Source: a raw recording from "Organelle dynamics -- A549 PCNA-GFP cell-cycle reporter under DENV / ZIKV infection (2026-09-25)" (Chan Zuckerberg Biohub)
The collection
Live A549 human lung adenocarcinoma cells, endogenously tagged with PCNA-GFP, were filmed uninfected (well C2), with Dengue virus (C3) or with Zika virus (C4), 33 fields per condition, on a correlative label-free and light-sheet microscope. It is a systematic collection; this field was not chosen for what it shows and may be uneventful. Fields of one well can overlap, so they are not independent replicates.
This movie: Zika virus infection, MOI 5, 70,000 cells seeded per well. Left panel: PCNA-GFP fluorescence (white), a reporter of DNA replication foci in S phase. Right panel: label-free phase of the same field, one plane. No channel reports which cells are infected. 91 frames, 30 min apart, from 3 h to 48 h after infection; virus was added before filming began. Scale 0.227 µm per pixel. The fluorescence is a projection that may not span the cells' whole depth, reduced in size, shown with gamma 0.55 and fixed contrast; the brightest parts can saturate. Bleaching, drift and focus were not corrected.

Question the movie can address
How do PCNA-GFP signal and pattern, cell division, cell shape and cell number behave over time in a Zika-exposed culture, and do they differ from the uninfected and Dengue wells?

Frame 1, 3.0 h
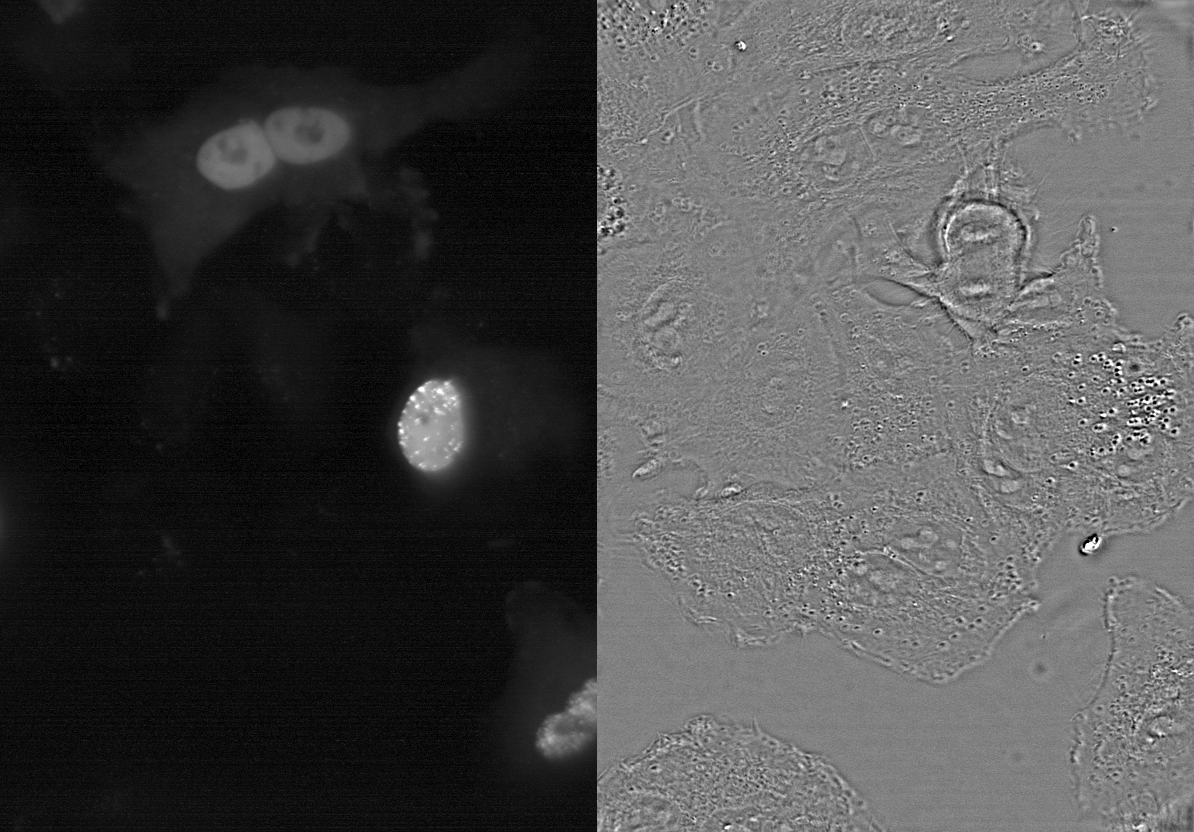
These are A549 lung epithelial cells, spread and adherent, early in exposure to Zika virus. PCNA is the sliding clamp that holds DNA polymerases on their template. It is diffuse in the nucleus in G1 and G2 and gathers at replication sites in S phase, from many fine foci early to fewer, larger ones late. Zika is an RNA virus that replicates on ER membranes in the cytoplasm, so PCNA reports the host cell cycle, not the virus. The movie asks whether cycling, division, shape and survival change as infection could proceed. At 3 h, known flavivirus biology would place infected cells around entry and first translation, but nothing here identifies them.

The culture is still cycling. One nucleus carries coarse, bright PCNA foci, many near its rim, suggesting mid-to-late S phase; a second, cut by the field edge, is also punctate. Two touching nuclei hold smooth PCNA excluded from nucleoli, so they are outside S phase, either recent sisters or a binucleate cell. A rounded cell anchored by retraction fibres contains two parallel chromatin plates, indicating anaphase, yet shows almost no PCNA signal. Several interphase nuclei are similarly dark, so the tag is probably undetectable in many cells, and their darkness cannot be read as cell-cycle state.

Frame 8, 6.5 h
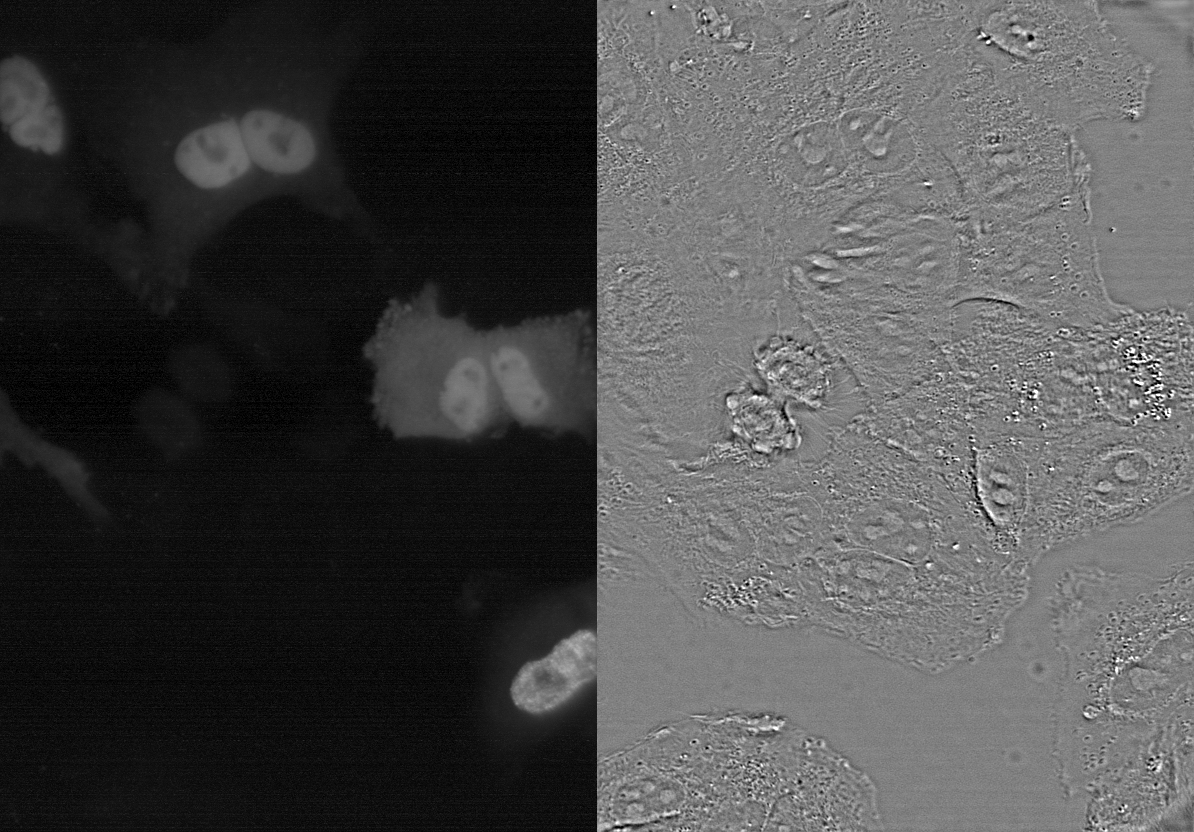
The focus-bearing cell finishes replication and divides within about 2.5 h. Its PCNA foci are gone by 3.5 h, as expected when clamps unload at the end of S phase, so at 3 h it was in very late S rather than mid S. Its nucleus stays smooth at 4 h. By 5 h the cell is round and PCNA fills it, because the nuclear envelope has broken down. By 5.5 h two spreading daughters have re-formed nuclei, which then regain contrast over the cytoplasm, probably by importing PCNA. G2 was therefore brief, with no sign of a block before mitosis.

Very faintly tagged neighbours divide too: the anaphase cell has flattened, another cell rounds by 4 h and is two joined round cells at 4.5 h, and a blebbing pair appears by 6.5 h, more likely cytokinesis than death, though only later frames can decide. The edge nucleus remains finely punctate, still replicating. The touching pair stays smooth in one apparent cytoplasm, favouring a binucleate cell. No Zika effect is evident yet.

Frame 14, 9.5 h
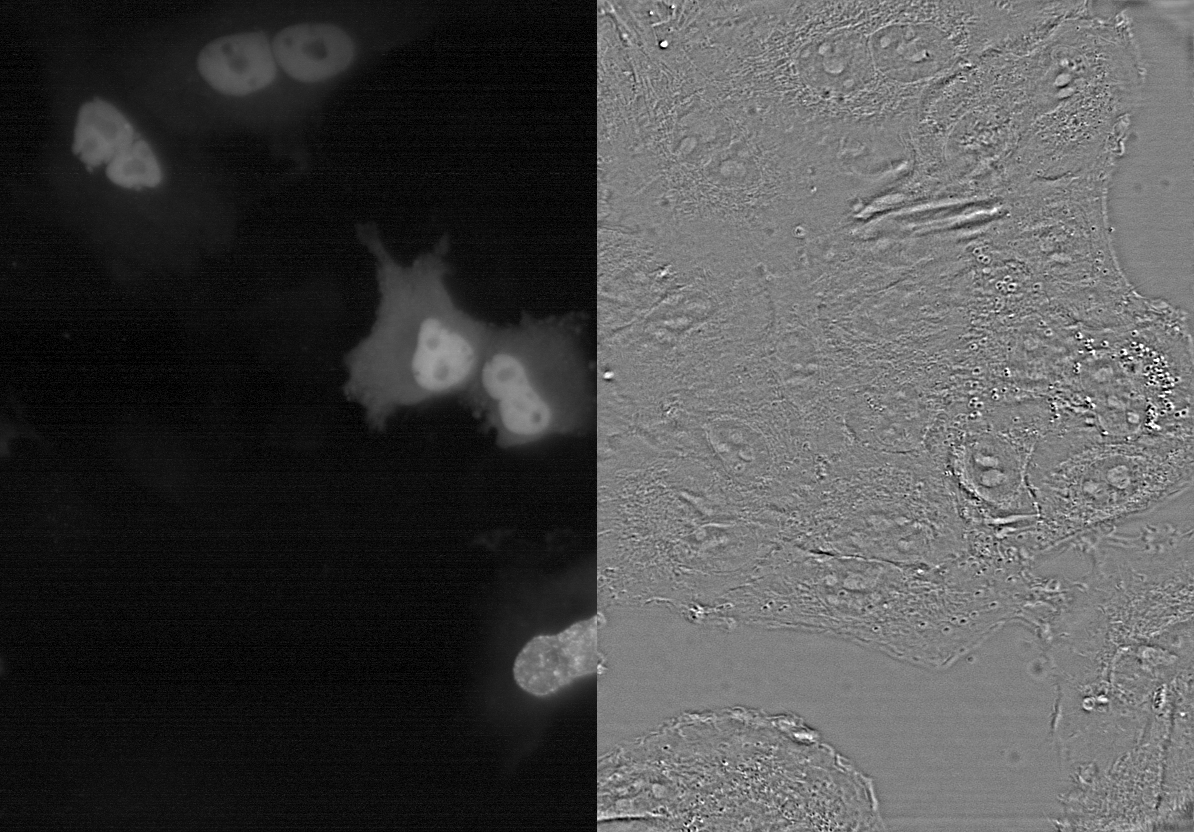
The culture keeps dividing and replicating, with no visible cytopathic effect by 9.5 h. The blebbing pair flattens into two adherent cells by 7 h, so it was finishing cytokinesis rather than dying. Another rounded pair appears at the field's side at 7 h and has spread or left view by 7.5 h, probably another division.

The tagged daughters rebuild interphase nuclei. PCNA gains contrast over the cytoplasm and leaves distinct nucleolar gaps, consistent with continued nuclear import and nucleolar reassembly. With no foci, both are probably in G1. One daughter extends a long protrusion by 8.5 h, then partly withdraws it, as its actin and adhesions support spreading and motility.

The edge nucleus shifts from fine texture to fewer, discrete PCNA foci, suggesting progress toward later S phase; replication is not stalled there. The touching nuclei travel together and stay smooth, further supporting a binucleate cell. Normal behaviour this early cannot tell whether these cells are infected.

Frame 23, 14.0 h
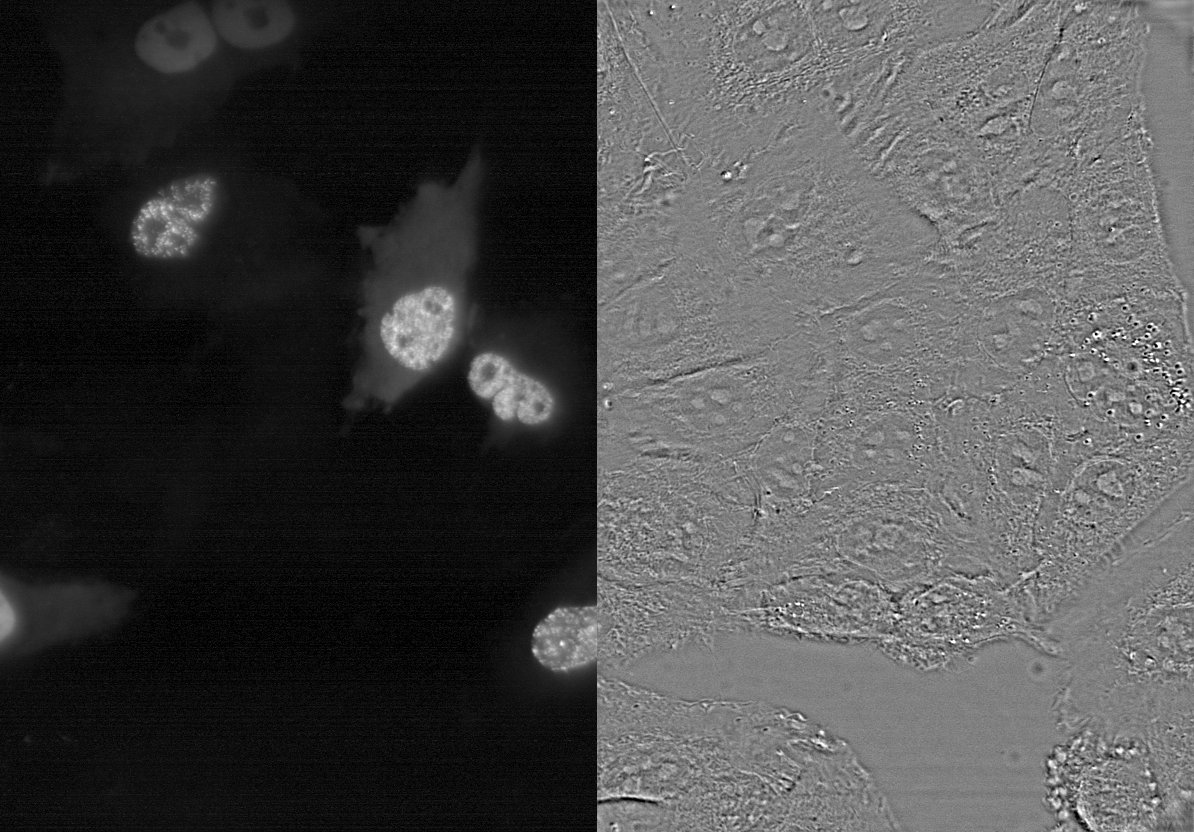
Both tagged daughters from the division near 5.5 h enter S phase, so their G1 checkpoint still lets replication start. The more spread daughter shows PCNA texture at 10 h and bright foci by 10.5 h; its sister, whose nucleus is lobed, stays smooth until 12 h and is focal at 12.5 h. That puts G1 at roughly 4.5 to 7 h, with the sisters out of step. In the first, clumped foci give way to a finer, more even pattern by 14 h as its nucleus enlarges, probably because more origins fire across the genome.

A second lobed or paired nucleus, in another cell, is smooth at 13.5 h and focal throughout by 14 h; both lobes start together, as expected with shared S-phase signals. The smooth pair drifting out of view remains non-replicating. The edge nucleus has held foci for about 11 h, a long S phase but not evidently stalled.

A cell along the gap divides: it is a rounded, joined pair at 13.5 h, already flattening by 14 h. Another rounds on retraction fibres at 13.5 h and blebs by 14 h; mitosis or early death both fit. Zika causes no visible block to S-phase entry here, though infection status is unknown.

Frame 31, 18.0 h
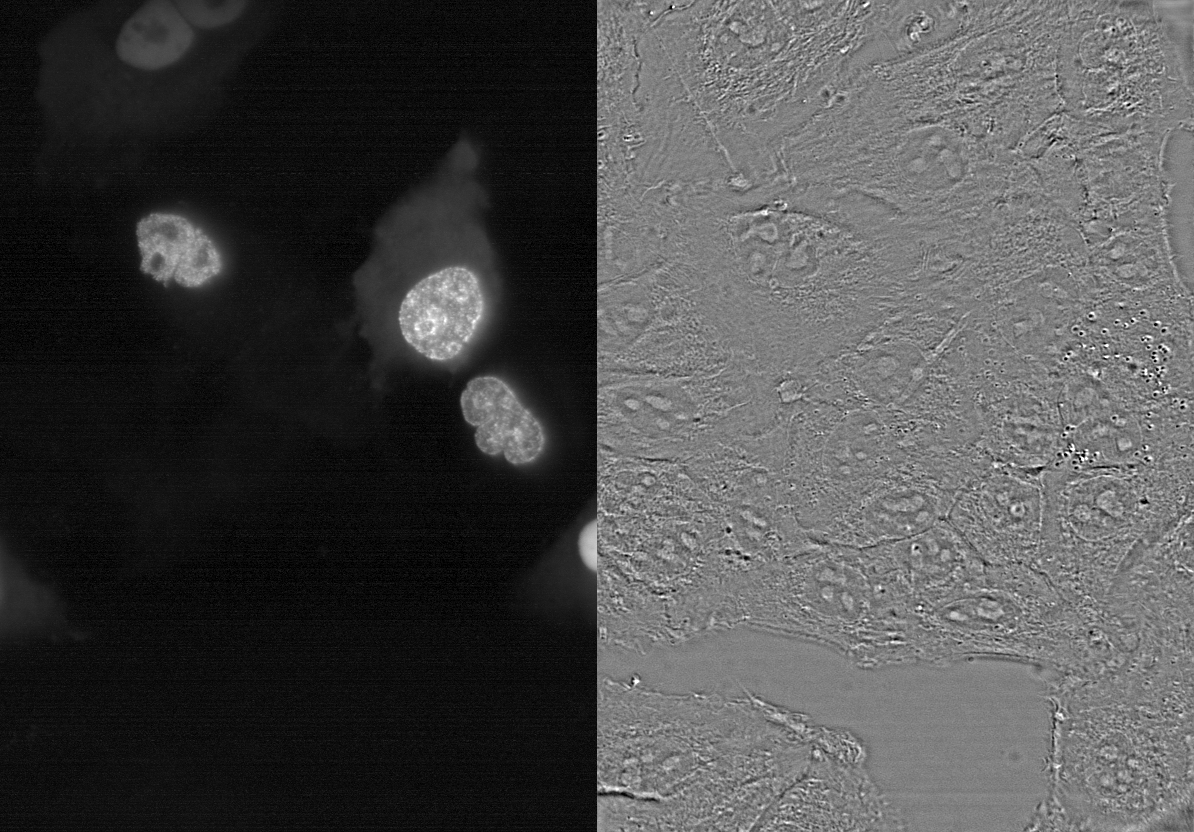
The edge cell finishes replicating its genome: its PCNA gathers into fewer, larger foci by 16 h, as expected when late heterochromatin is copied, then turns smooth by 16.5 h as clamps unload. It is probably in G2 at 18 h. With foci since 3 h, its S phase lasted at least 13 h, slow but not blocked.

The spread tagged daughter advances toward mid S, with PCNA increasingly marking the nuclear rim and internal clusters. Its lobed sister, which started about 2.5 h later, and the second lobed nucleus in the other cell keep finer foci and still replicate. The smooth pair has shown no S phase for 15 h. In other work p53, which A549 retain, can hold tetraploid cells in G1 (PMC4224386), but normal fibroblasts made binucleate did not arrest (PMC554097), so this is only a possible reason.

Untagged cells still divide: a joined rounded pair at 15.5 h is re-spreading by 16 h. The blebbed cell from 14 h flattens by 15.5 h, arguing against death. One granule-laden cell stays adherent; its granules could be lipid droplets or vacuoles, and nothing ties them to Zika.

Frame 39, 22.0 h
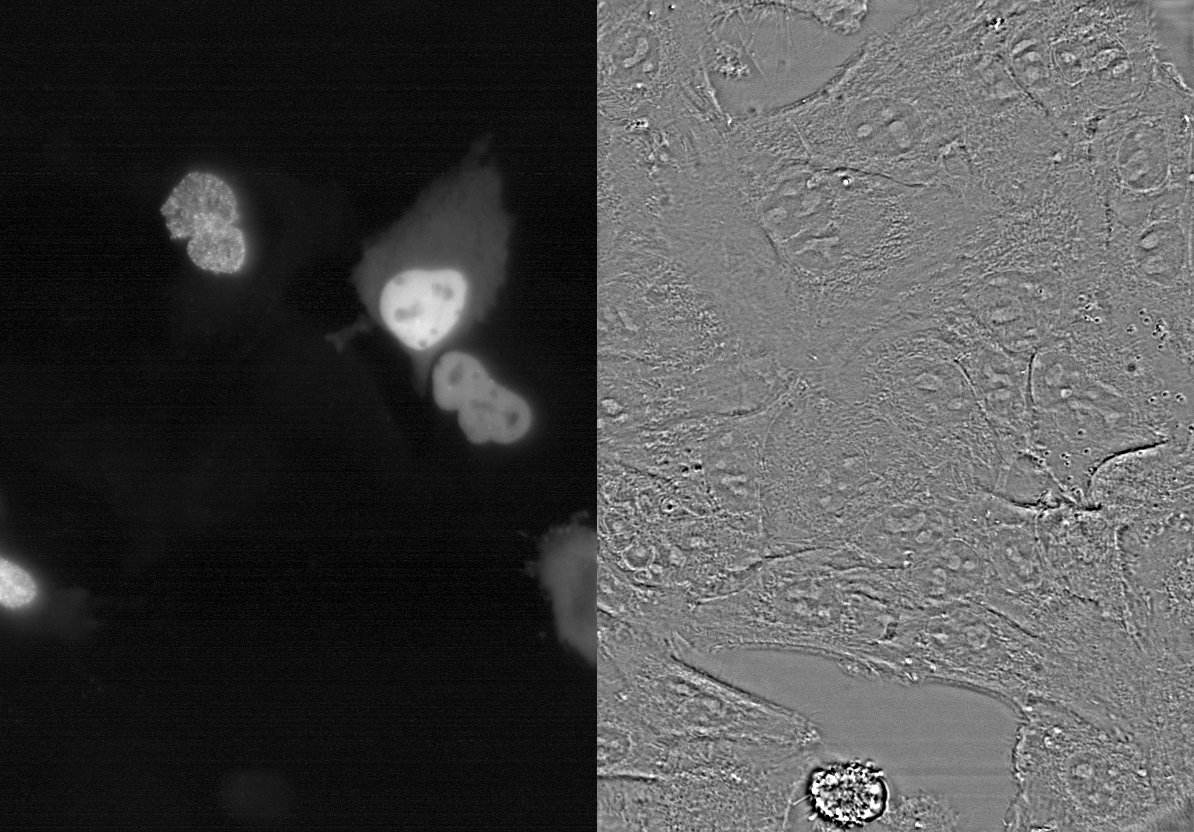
Two more cells finish copying their DNA, so replication can still complete at 22 h in this culture. They are the two sisters born near 5.5 h. In the spread one, PCNA concentrates from rim and internal clusters into large, late-S foci by 20.5 h, then is smooth with clear nucleolar gaps by 21 h as clamps unload. With foci since about 10 h, its S phase lasted roughly 11 h. Its lobed sister follows, with sparse bright foci in all lobes at 21.5 h and none by 22 h, about 9.5 h after it began. Both are probably in G2. The second lobed nucleus, in the other cell, keeps fine foci, and a cell entering at the opposite edge is also focal.

The edge cell thought to be in G2 enters mitosis about 2 h after its S phase: PCNA floods its cytoplasm by 18.5 h as the nuclear envelope breaks down, the cell is round at 19 h, and a spreading cell with a re-forming nucleus occupies the place by 20.5 h, though its sister lies out of view or unresolved.

One granular, faintly tagged cell stays rounded beside the gap from 19 to 22 h. That is long for the divisions seen here, so dying is likelier than delayed mitosis; Zika cannot be assigned as the cause.

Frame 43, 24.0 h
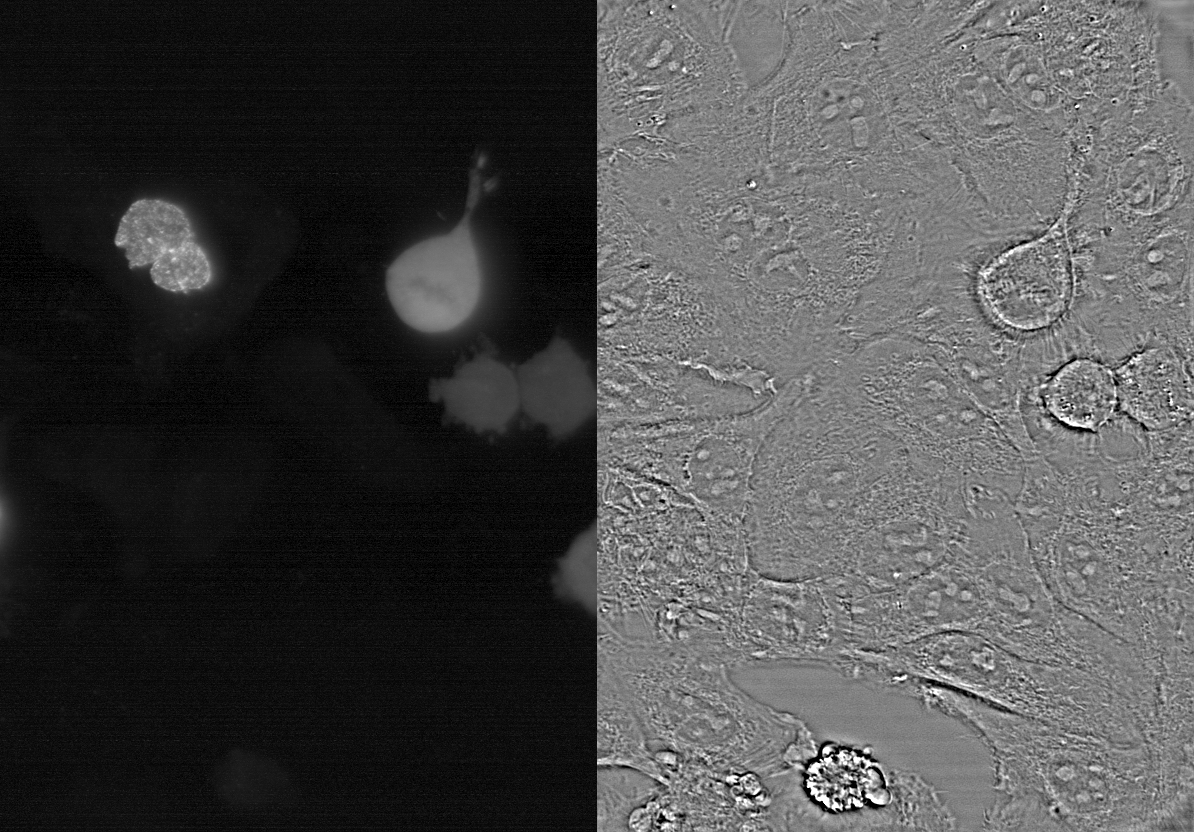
Both tagged sisters that finished S phase now enter mitosis, so the route from replication to division still works in them at 24 h. The spread cell keeps a smooth nucleus through 23.5 h. By 24 h it has rounded on a tether and PCNA fills it after envelope breakdown; the central dark band is probably the metaphase plate, whose condensed chromosomes exclude PCNA. Its G2 lasted about 2.5–3 h.

Its sister's lobed nucleus folds by 23.5 h, and a rounded, joined pair with diffuse PCNA takes its place by 24 h, most likely the same cell in cytokinesis. That gives it a G2 of about 2 h or less, so the sisters, 2.5 h apart at S-phase entry, reach mitosis almost together. The second lobed nucleus gains brighter, discrete foci, suggesting progress toward later S phase; it has now replicated for about 10 h.

The granular cell beside the gap stays round beyond 4 h and swells a bleb, making death likelier. Vesicular clusters near it by 24 h may be dying-cell fragments; Zika's role remains unproven.

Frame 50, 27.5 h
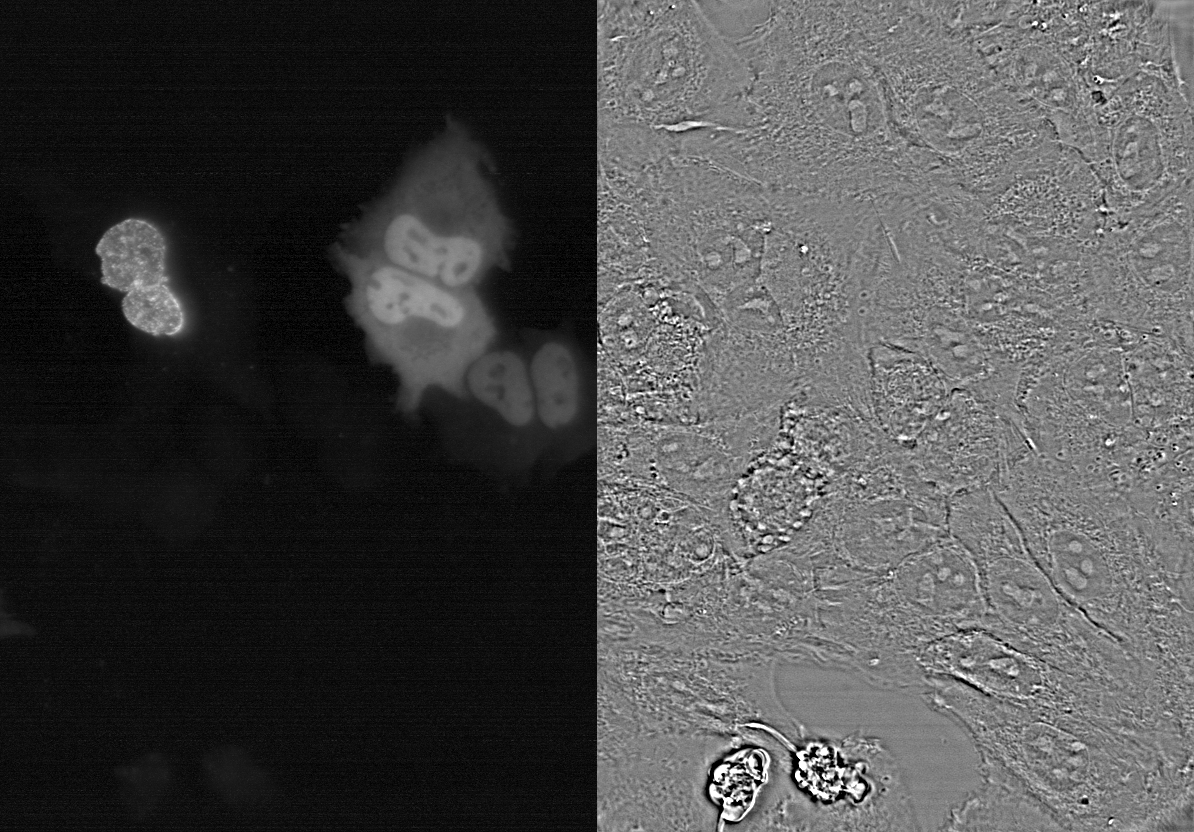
Both tagged mitoses end in two cells, so spindle function and cytokinesis still work in them. The metaphase cell separates its chromosomes by 24.5 h, and by 25 h its daughters have rebuilt nuclei that hold PCNA above the cytoplasm, with nucleolar gaps. The adjacent pair also re-forms two smooth nuclei, confirming cytokinesis. All four are granddaughters of the cell that was in late S at 3 h, and all lack foci, as in G1.

From 26 h the brighter daughters' nuclei become curved or lobed, and by 27.5 h each indents beside a PCNA-poor cytoplasmic zone. This could be a Golgi–centrosome region; in other work Zika also builds a toroidal, ER-derived replication compartment beside the nucleus (PMC13517270), but nothing marks virus here.

A faintly tagged cell rounds by 26 h and is a spreading pair by 26.5 h. Its neighbour contracts, looks furrowed at 27 h, then flattens, blebbed, without resolvable daughters. The second lobed nucleus still replicates, with more rim foci.

Beside the gap, the granular cell fragments into blebs and a second cell shrinks into a compact body by 26 h; both are probably dying, cause unknown.

